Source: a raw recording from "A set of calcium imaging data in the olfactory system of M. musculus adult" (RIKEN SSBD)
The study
In vivo two-photon GCaMP imaging at several levels of the adult mouse olfactory system, comparing activity during nasal airflow (natural breathing, artificial sniffing or continuous flow) and during odors at several dilutions.

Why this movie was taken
It is one trial of a concentration series that includes benzaldehyde dilutions, valeraldehyde and a blank. Odor and dilution (benzaldehyde 1:8100) are inferred from the file label. The mouse is living and tracheotomized, with artificial sniffing, one cycle per 0.6 s (inferred). GCaMP3 reports calcium in mitral/tufted cells, inferred to be dendrites in glomeruli. Both panels show the same 437 x 24 µm strip, 0.66 µm per pixel. Top: fluorescence in gray, fixed contrast, lightly smoothed. Bottom: dF/F against the mean of 48-53 s, blurred 4 µm: black no change, red +30%, yellow +80%, white +150% or more, blue -25%, cyan -50%. There are 207 frames, 0.106 s apart, each the mean of 3 scans, covering 48.0-69.9 s of a 73 s recording. Stimulus times were not recorded; odor onset near 55 s (about frame 66) is inferred from other trials of the series, and its end is unknown. No motion or bleaching correction, so drift or focus shifts can mimic dF/F changes.

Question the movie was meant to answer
Does the calcium signal in this strip change around the presumed odor time or with the sniff cycle, and if so where, when and in which direction?

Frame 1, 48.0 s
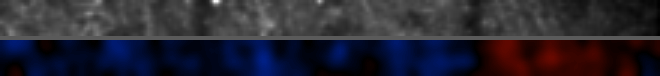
The strip crosses the glomerular layer of the olfactory bulb, where axons of sensory neurons sharing one odorant receptor converge on the apical dendritic tufts of mitral and tufted cells. Odor or airflow drives the sensory neurons, their glutamate depolarizes the tufts, and calcium entering the dendrites brightens GCaMP3. Periglomerular and short-axon cells can hold this drive down, so a glomerulus may also fall below its resting level. Each artificial sniff, about every 0.6 s, can by itself excite sensory neurons, partly because they are mechanosensitive. The trial asks what very dilute benzaldehyde adds to that rhythm.

No odor is expected yet. The neuropil has a mottled resting fluorescence, crossed by dark gaps that are probably glomerular borders or vessels. Calcium is already uneven: beyond the far gap, a stretch some 85 µm long, about the width of a glomerulus, sits about 8% above its own baseline mean, while most of the remaining tissue is about 5% below its mean. Glomeruli at different phases of the sniff cycle could produce this split, since the baseline averages over several sniffs. A single frame cannot separate that from slow spontaneous activity or a small focus shift; repetition every five to six frames would favor sniff coupling.

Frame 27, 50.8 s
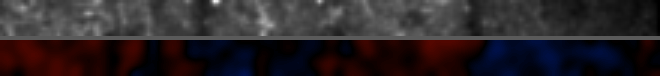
Calcium in the dendritic tufts is rising and falling with each artificial sniff, before any expected odor, and the tissue across the far gap runs in the opposite phase. The stretch beyond that gap, raised at 48.0 s, is now about 3% below its mean, while the glomerular tissue just before the gap and the far opposite end of the strip sit about 5% above theirs. The swing has already repeated several times: the middle of the strip peaks near 48.2, 48.9, 49.5, 50.0 and 50.7 s, and the stretch beyond the gap near 48.0, 48.6, 49.2 and 49.8 s, about 0.6 s apart. Slow spontaneous drift would not keep this time.

Most neighboring glomeruli therefore rise together within about 0.1 s of each other, and one region peaks roughly half a cycle away, as is known from other mitral/tufted recordings, where receptor input and local inhibition shape the timing. The swings are small, about 5-15%, and the end of the strip follows the rhythm only loosely. The neuropil texture stays in place and signs flip at a border, so uniform focus shift is unlikely, though uneven tissue motion remains possible.

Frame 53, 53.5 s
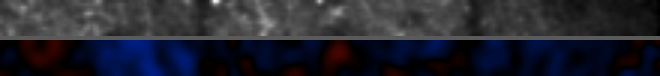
Before any expected odor, the mitral/tufted dendrites keep pulsing once per sniff in glomerulus-sized blocks. The middle stretch and the tissue before the far gap hold the 0.6 s rhythm closely, with peaks near 51.3, 51.8, 52.5, 53.1 s, so airflow probably drives their sensory input at each inhalation. The tuft region just before the first dark gap follows the same beat a little later and less evenly: one pulse at 51.9 s reaches about 19%, twice its usual size, and by 52.1 s it is still raised while the region across the gap has dropped to about -8%. By 53.5 s the first region has fallen to about -8% in its turn.

The abrupt change at this border fits separate sensory drive to neighboring glomeruli, with a lag of about 0.1 s, and local inhibition may add to the dips. The tissue does not shift during the large pulse, so motion is an unlikely cause. Pulse size varies from sniff to sniff more than pulse timing does.

One compact spot, perhaps a juxtaglomerular cell body or thick dendrite, rises from about 51 s and peaks near 15-20% at 52.5-53.2 s without clear sniff pulses. Slower calcium or a slight local focus change could explain it.

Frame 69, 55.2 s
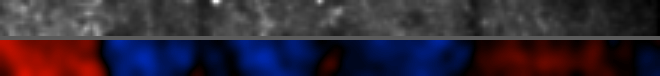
The mitral/tufted tufts at the end of the strip before the first dark gap show their largest calcium rise so far, about 18% above baseline at 55.2 s and up to 24% in places. It stops abruptly about 70 µm in, and the neighboring tissue up to the gap is about 10% below its mean, as expected if separate glomeruli meet there. The timing fits the presumed odor onset, and a sensitive receptor could respond even at 1:8100. But this is one frame, and a strong sniff could do the same; persistence would favor odor.

Beforehand, this end makes only small rises at 53.7, 54.4 and 54.9 s, of 6-8%, while the stretch beyond the far gap rises at 54.1, weakly at 54.6, and again at 55.2 s. This alternation at about 0.6 s continues the sniff rhythm. The tissue before the first gap pulses with its neighbors until 54.3 s, then stays below its mean. In the blank trial of this series it sinks at the same time, so a change in airflow before odor delivery is a likelier cause than inhibition driven by benzaldehyde.

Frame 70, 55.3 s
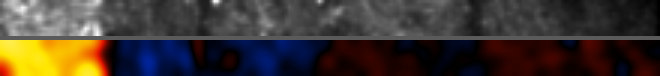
The mitral/tufted dendrites of the end glomerulus are now strongly activated: their calcium has jumped from about 18% to roughly 75% above baseline in 0.1 s, several times any earlier sniff-related swing. The rise fills the tuft and stops at the same border about 70 µm in, as expected if one receptor's sensory axons drive all its dendrites together. Near that border, the same bright dendritic spots intensify in place, so tissue movement is unlikely.

Size and timing favor a benzaldehyde response, which would make this a sensitive glomerulus at 1:8100. In the blank trial the same glomerulus is still at baseline at this moment and later rises by only 10-25%, so an airflow or valve effect can account for only a small part. The steep rise probably reflects sensory input from one inhalation triggering a synchronous burst, which GCaMP3 lags slightly.

The adjacent tissue stays about 7% below its mean, and the tissue before the far gap recovers to baseline. Inhibition does not visibly deepen as this glomerulus activates, which weakens lateral inhibition from it as the cause of those dips.

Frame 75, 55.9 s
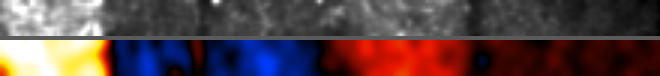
Two glomeruli now respond, with different dynamics. Mitral/tufted dendrites in the end glomerulus keep accumulating calcium, past 100% above baseline by 55.4 s and averaging about 130% by 55.9 s, with a quarter of the tuft at or above 150%. The climb slows without an obvious dip between sniffs, probably because strong drive outlasts each inhalation and GCaMP3 decays slowly.

A second tuft region, about 80 µm wide and ending at the far gap, jumps to about 18% at 55.4-55.5 s, falls to 9% by 55.8 s, then rebounds to 26% and is still rising at 55.9 s. That spacing is close to one sniff, so weaker input probably arrives with each inhalation. In the blank trial this tuft shows only its ordinary pulses of under 10%, so benzaldehyde probably enhances it.

Between them, the tissue just beyond the first gap sinks to about -12%, and to about -23% in its deepest part. In the blank it briefly jumps to about +25% at 55.4 s instead, so this dip goes with the odor trial. Periglomerular or short-axon cells could cause it, though falling sensory drive would look alike. The tissue before the first gap is as low in the blank, so its dip needs no benzaldehyde.

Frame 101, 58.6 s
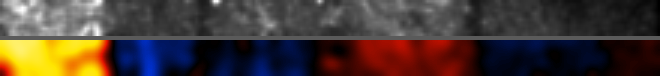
The end glomerulus has passed its peak, but its mitral/tufted dendrites are still strongly driven, and both responders now pulse once per sniff. Calcium in the end glomerulus falls from about 128% above baseline at 55.9 s to roughly 80% by 58.6 s, slower than GCaMP3 would probably decay if input had stopped. Shallow dips appear on the way, near 56.3, 57.0, 57.6 and 58.2 s, about 0.6 s apart. Continued benzaldehyde input that is weakening fits best, through receptor adaptation, presynaptic inhibition of sensory terminals, or falling odor. In other mitral/tufted recordings, habituation after longer odor exposure arose mainly in the sensory neurons (PMC4585128). The border stays sharp, so the activity does not spread.

The second tuft builds over its first sniffs, reaching about 47% at 56.1 s and 49% at 56.6 s, and then weakens with every cycle: 41% at 57.2 s, 33% at 57.9 s, 29% at 58.4 s, with troughs of 10-20% between.

The tissue before the first gap stays 5-10% below its mean with its pulses nearly lost, much as in the blank. That beyond the gap is lowest at 56.4 s, near -15%, and then recovers toward its mean in sniff-timed steps, so its suppression eases while both responders are still active.

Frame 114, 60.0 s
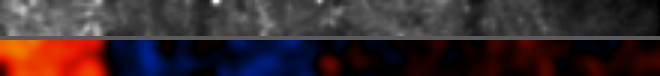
Both responding glomeruli keep the shared sniff rhythm, and the dips between sniffs deepen. Calcium in the end glomerulus's mitral/tufted tuft is about 84% above baseline at 59.0 s, drops to roughly 43% at 59.4 s, recovers to 77% by 59.6 s, then falls to about 36% at 60.0 s. The second tuft moves with it: near 23% at 59.1 s, 3% at 59.4 s, 21% at 59.6 s, then baseline. Peaks about 0.6 s apart fit sniff-driven input. Drive probably lapses more fully between inhalations now than during the early response, when the dips were shallow.

The last fall is the lowest since the response built up, and each peak is also lower than the one before, so the response is weakening; less odor or adaptation could explain it.

The tissue between the responders is mostly 5-10% below its mean, yet both parts rise slightly above at 59.8 s and sink again by 60.0 s. Its suppression is therefore not constant. Sniff-timed sensory drive is breaking through as the responders weaken, perhaps because inhibition from them is easing.

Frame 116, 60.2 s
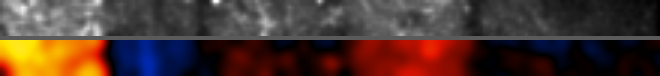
The next sniff brings the drive back, so the low point at 60.0 s was a trough between inhalations and not the end of the response. Calcium in the end glomerulus's mitral/tufted dendrites climbs from about 36% to 62% above baseline, mostly within the first 0.1 s. The second tuft rises from baseline to about 12%, then 20%. Both were last high at 59.6 s, about one 0.6 s cycle ago, which fits sniff coupling. The end glomerulus's quick recovery suggests that benzaldehyde still reaches its sensory neurons, although this peak is lower than the 77% of the last sniff, so partial adaptation or a falling odor level is likely.

The tissue between them splits at the first gap: beyond it, calcium rises from about -6% to 5%, while before it the dendrites are still near -9%. The part before the gap last rose about 0.2 s after the responders, so it may simply be due later in the sniff. Tissue beyond the far gap slips slightly as the others rise, consistent with the opposite sniff phase seen earlier.

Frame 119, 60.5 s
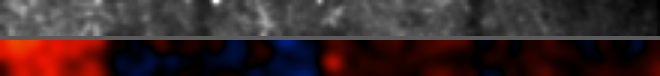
The drive from the last inhalation is lapsing, and the glomeruli fall out of it in sequence. Calcium in the end glomerulus's mitral/tufted dendrites drops from about 62% above baseline at 60.2 s to roughly 25% at 60.5 s, while the second tuft declines steadily from 20% to about 5%. This trough comes about 0.5-0.6 s after the one at 60.0 s and is lower, so the response weakens while benzaldehyde input still arrives in pulses.

The tissue before the first gap runs later: it climbs from about -9% to 4% at 60.4 s, then dips to about its mean. It also rose at 59.8 s, 0.6 s earlier, again about 0.2 s after the end glomerulus peaked. Later sensory drive or release from inhibition could explain that delay.

Beyond the far gap, calcium edges above its mean at 60.5 s as the others fall, in opposite phase. A compact structure near the edge of the second tuft is raised by about 20%. It lies roughly 8 µm from the spot that brightened before odor, which has returned close to its mean, so the two are probably different cells or processes.

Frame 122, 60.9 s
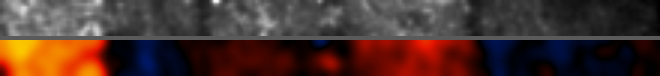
The next inhalation drives the responding glomeruli again, though a little less than the last. Calcium in the end glomerulus's mitral/tufted dendrites edges up at 60.7 s, jumps to roughly 53% above baseline by 60.8 s, then levels off. The second tuft starts its main rise at the same time but is still climbing at 60.9 s, to 17%, perhaps because its weaker sensory input builds more slowly. These highs come about 0.6 s after those at 60.2 s and are smaller than the 62% and 20% reached then, so benzaldehyde input still arrives with each sniff but continues to fade or to meet adapted sensory neurons.

The tissue beyond the first gap follows about 0.1 s later, from roughly -5% to 6%, and its own sniff peaks have been growing while the responders weaken. The tissue before that gap remains slightly below its mean. Beyond the far gap, calcium slips below its mean as the others rise, again in opposite phase. The compact structure barely changes, which suggests that its calcium does not follow each sniff closely.

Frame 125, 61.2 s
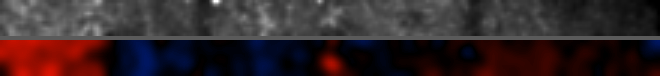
The mitral/tufted dendrites are emptying of calcium again between inhalations, and the end glomerulus falls to its lowest level since the response built up. It drops from about 52% above baseline at 60.9 s to roughly 19% at 61.2 s, losing more than half in 0.3 s. That is fast enough to suggest that sensory drive nearly stops and GCaMP3 simply decays. Successive troughs (36, 25 and 19% at 60.0, 60.5 and 61.2 s) and the last two peaks (62 and 53%) are both getting lower, so each inhalation adds less and leaves less residual calcium.

The second tuft falls from 17% to baseline. The tissue on both sides of the first gap peaks later, at 61.0 s, about 0.6 s after its last rise, then drops below its mean, which supports slightly delayed sniff timing there. Beyond the far gap, calcium rises to about 5% above its mean only at 61.2 s, again in opposite phase. The compact structure stays raised throughout, as expected for slower calcium.

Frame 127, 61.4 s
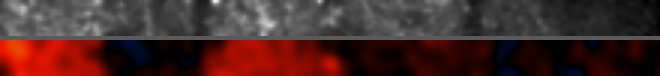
The middle glomerulus, which had been pulsing only weakly with each sniff, now gives a much larger pulse as the strongest responder weakens. Just beyond the first gap, mitral/tufted dendrites over about 75 µm rise from slightly below their mean at 61.2 s to about 19% above it by 61.4 s. Their recent peaks had grown sniff by sniff, but only to 10%. The rise fills a block with clear borders and the same bright dendrites intensify in place, so real activation is likelier than movement.

The end glomerulus refills only to about 25%, far below its last peaks of 62 and 53%. The second tuft reaches only about 5%. Benzaldehyde drive is probably ending. In the blank trial other parts of the strip also change at about this time, which suggests that the stimulus valve switches here. The middle glomerulus could then rebound through release from inhibition or respond to the odor's removal; juxtaglomerular neurons with calcium rises at odor offset are known from other recordings (PMC3578271). Before the gap, calcium recovers only to baseline at 61.4 s, again late.

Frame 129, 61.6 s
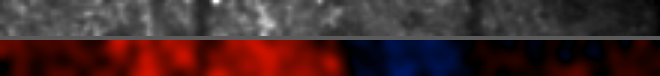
The balance between glomeruli reverses: the strongest responder empties while its neighbors become the more active tissue. Calcium in the end glomerulus's mitral/tufted dendrites falls from about 25% above baseline to 16% at 61.5 s, then to 7%, its lowest since the response began. The last refill was therefore brief, and benzaldehyde drive is probably gone. The fall is smooth, about 9% of baseline in each 0.1 s, and the tissue does not move, so loss of sensory drive explains it without motion.

The dendrites before the first gap jump from baseline to about 19% at 61.5 s, about 0.5-0.6 s after their last peak and several times larger than it. In the blank trial the same tissue also jumps at 61.5 s, to about 13%, so part of this pulse is probably set off by the valve or airflow change and not by benzaldehyde. Beyond the gap, the middle glomerulus peaks at 61.5 s near 26% and begins to decline; there the blank shows only its ordinary pulse of about 6%.

The second tuft sinks to about 5% below its mean, undershooting its recent baseline troughs, through lost drive or inhibition.

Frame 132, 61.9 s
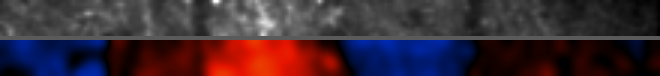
The glomeruli have now traded roles. The middle glomerulus takes a second, stronger pulse of activity, while both former responders drop below their pre-odor level. Calcium in its mitral/tufted dendrites dips from about 26% above baseline to 12% at 61.7 s, then climbs to about 28% by 61.9 s, and to nearly 40% in its center, filling the same block. A repeat near the sniff interval makes an isolated spontaneous burst less likely; sniff-driven input onto dendrites freed from inhibition, or an odor-off response, could explain it.

The end glomerulus reaches baseline at 61.7 s and sits 5-8% below it by 61.8-61.9 s, still falling. Its refill was due about now and has not begun, so benzaldehyde drive has probably ended or become ineffective; adaptation or inhibition could produce the undershoot. The second tuft deepens to about -11% without recovering.

Before the first gap, calcium falls to 5-7%. Beyond the far gap it peaks at 61.7 s, about 0.5 s after its last rise, so sniff-related timing persists.

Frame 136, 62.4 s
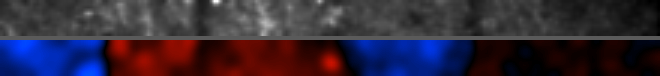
The sniff rhythm continues in some glomeruli while the former responders stay silent. In the middle glomerulus, mitral/tufted calcium peaks near 32% above baseline at 62.0 s, about 0.5-0.6 s after its last peak, then falls to roughly 10% by 62.4 s. The dendrites before the first gap peak about 0.1 s later, at 22%, and decline less. This repeated order supports sniff-timed input reaching neighboring glomeruli at slightly different phases, and the larger peaks suggest a rebound or an odor-off response.

The end glomerulus misses its refill for a full cycle and sinks to about -17%, while the second tuft stays near -12% without a pulse. Since their neighbors still pulse, stopped airflow is an unlikely cause. The baseline mean included ordinary airflow-driven activity, which in other mice contributes to the resting calcium of glomeruli (PMC13116878), so adapted sensory neurons or lingering inhibition could remove it; uniform bleaching would not fit. Beyond the far gap, calcium dips just after the middle glomerulus's peak and edges back up by 62.4 s.

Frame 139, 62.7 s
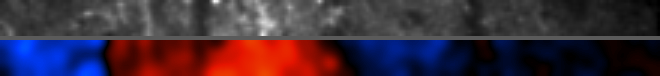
The middle glomerulus takes a third enhanced pulse of activity. Calcium in its mitral/tufted dendrites holds near 10% above baseline until 62.5 s, jumps to about 21% by 62.6 s and reaches 30% at 62.7 s. The rise comes about 0.6 s after the last one, as expected for sniff-driven input. It approaches the previous peak and starts from a similar trough, so the enhanced response is holding up and not fading like a brief rebound. Lingering disinhibition or stronger sensory input could sustain it.

The end glomerulus misses a second refill, settling near -19%, so its silence is not one skipped sniff. Since 61.4 s it has approached this floor smoothly, with a time constant of about 0.4 s, as if its drive stopped once and GCaMP3 then cleared. The second tuft eases from about -12% to -8%, its first weak sniff pulse since the response ended.

Before the first gap, calcium slips to about 9% at 62.5 s and is just beginning to rise, to 14%. Beyond the far gap, calcium edges up at 62.5 s, then falls slightly below its mean as the middle glomerulus climbs, again in opposite phase.

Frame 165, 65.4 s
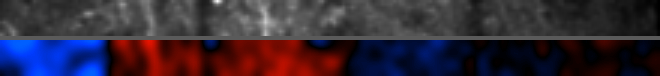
The odor response has given way to a redistribution of activity that outlasts it by seconds. The middle glomerulus's mitral/tufted dendrites stay above baseline throughout while pulsing with every sniff: peaks climb from about 31% at 62.8 s to 37-38% at 63.3 and 63.9 s, then ease to 28-29% at 64.6 and 65.0 s, with troughs of 12-20% between. More than 3 s of enhancement makes a brief rebound unlikely; lingering disinhibition or stronger sensory drive fits better. In the blank trial this glomerulus keeps to its ordinary swings around baseline, so the enhancement follows the odor.

The end glomerulus remains about 20% below its mean without a visible pulse, so its suppression is stable, probably from adapted sensory input or persistent inhibition; the blank shows only a few percent. The second tuft instead recovers sniff by sniff, its peaks rising from about -8% at 62.7 s to 4% at 65.1 s.

The dendrites before the first gap also pulse with each sniff, at 16-26% with troughs near baseline, and 34% at 65.1 s. At 65.4 s bright processes shift sideways by about 1 µm for a frame or two, so tissue motion exaggerates the local changes then, including dips beside the compact structure.

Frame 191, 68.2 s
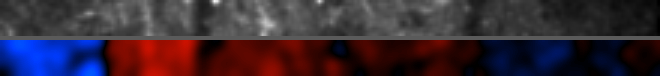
The middle glomerulus is losing its enhancement, so the redistribution is winding down. Its mitral/tufted dendrites still pulse with every sniff, with peaks of 26-28% at 65.6, 66.3 and 66.9 s, but then only 18% at 67.5 s and 15% at 68.1 s. The troughs sink too, from about 14% at 65.4-66.0 s to 7-11% and then to baseline at 67.8 s. Disinhibition or extra sensory drive is probably fading.

The dendrites before the first gap swing more widely, with peaks of 17-24% on every sniff and troughs that reach baseline at 66.7, 67.2 and 67.9 s. The processes brighten in place, which fits sniff-timed input. The dips beside the compact structure are gone by 65.9 s, supporting brief motion at 65.4 s, and that structure itself is fading.

The second tuft now rises 5-9% above baseline with each sniff, close to its pre-odor swing, so it is recovering. Beyond the far gap, calcium mostly moves in the opposite phase. The end glomerulus stays about 20% below its mean: its suppression outlasts its neighbors' changes, favoring a local cause such as adapted sensory input.

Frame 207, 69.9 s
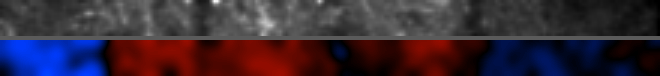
The three central glomerular regions go on pulsing together, so sniff-timed drive outlasts the odor response. Mitral/tufted calcium before the first gap, in the middle glomerulus and in the second tuft is high near 68.2, 68.7, 69.4 and 69.9 s, with lows between, about one cycle per 0.6 s. They rose together within about 0.1 s before the odor as well, so this is a return to the resting pattern. Beyond the far gap, calcium still moves oppositely, as it did at the start. That opposition and the steady end glomerulus argue against uniform focus shift, and the tissue barely shifts sideways with the sniffs.

The middle glomerulus makes one stronger pulse, about 23% at 68.7 s, but its lows reach baseline and its later peaks are about 15%: the sustained enhancement has mostly faded, leaving sniff pulses. The second tuft, previously suppressed, reaches 8% again, as if its sensory drive has recovered.

The end glomerulus remains about 19% below its mean without clear pulses. In the blank trial it ends within a few percent of its mean, which ties the suppression to the preceding response; whether adaptation or inhibition holds it there needs a longer recording.

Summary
In the olfactory bulb, sensory axons sharing one receptor drive the mitral/tufted dendrites of one glomerulus, while local interneurons restrain them. Before the presumed odor (48.0-54.9 s), dendritic calcium already pulsed once per sniff, every 0.60 s, usually by 5-15%. The central glomeruli rose within about 0.1 s of each other; the tissue beyond the far gap ran half a cycle away. From 55.2 s the end glomerulus activated steeply, averaging about 130% above baseline by 55.9 s within a sharp border. A second tuft responded in pulses, strongest at 56.1-56.6 s (47-49%). Both then weakened with nearly every sniff while still pulsing. From about 61.3 s this drive lapsed: both fell below baseline by 61.9 s, while the middle glomerulus, whose pulses had been growing, rose to 37-38% at 63.3-63.9 s and stayed enhanced until about 67 s. By 69.9 s the central regions were back near their resting rhythm, but the end glomerulus remained about 20% below its mean. Adaptation, inhibition and disinhibition are possible causes, none of them measured here.

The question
Yes, on both counts. Calcium changes near the presumed onset: the end glomerulus rises at 55.2-55.9 s, the second tuft more modestly, and the tissue just beyond the first gap dips by 10-15%. A reversal at 61.3-61.9 s lowers both responders and raises the middle glomerulus. Sniff coupling holds from the first seconds to the last, except in the end glomerulus, which follows it loosely before odor and loses it after. In the blank trial the end glomerulus rises only 10-25%, the second tuft shows no onset response, and neither the lasting end-glomerulus suppression nor the middle enhancement appears, so benzaldehyde is very probably the cause. The dip before the first gap also occurs in the blank and is probably an airflow effect. Odor times are unrecorded and each condition is one trial; changes in the blank near 55.3 and 61.5 s suggest that the valve switches then.

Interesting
1. The end glomerulus stays suppressed from 61.8 s to the end, after the second tuft recovers. It falls smoothly with a time constant of about 0.4 s to a steady floor, and the 1:2700 trial ends the same way. Its sensory neurons may be adapted, as after longer odor exposure in other mice (PMC4585128), or its tuft inhibited. I am sure of the drop, less of its cause. Longer recordings, with calcium imaged in the sensory terminals and GABA receptors blocked, would help separate these.

2. The middle glomerulus gains activity as the strongest responder fades, perhaps through disinhibition or an odor-off input; juxtaglomerular neurons with off responses are known (PMC3578271). Its mean at 61.5-64 s is about 1% in the blank, 25% here, 36% at 1:2700 and 49% at 1:300, so the effect grows with concentration, in single trials. Varied odor duration, and silencing of short-axon cells, could test the cause.

3. The tissue beyond the far gap pulses about half a cycle away from its neighbors before, during and after odor, and in the blank too, so this timing belongs to the region and its airflow-driven input, and odor does not reset it. Sideways tissue motion locked to the sniff is far too small to produce it, though motion in depth is not excluded. Faster imaging with recorded sniffs, and of sensory terminals, would show whether the delay arises in the nose or in the bulb.

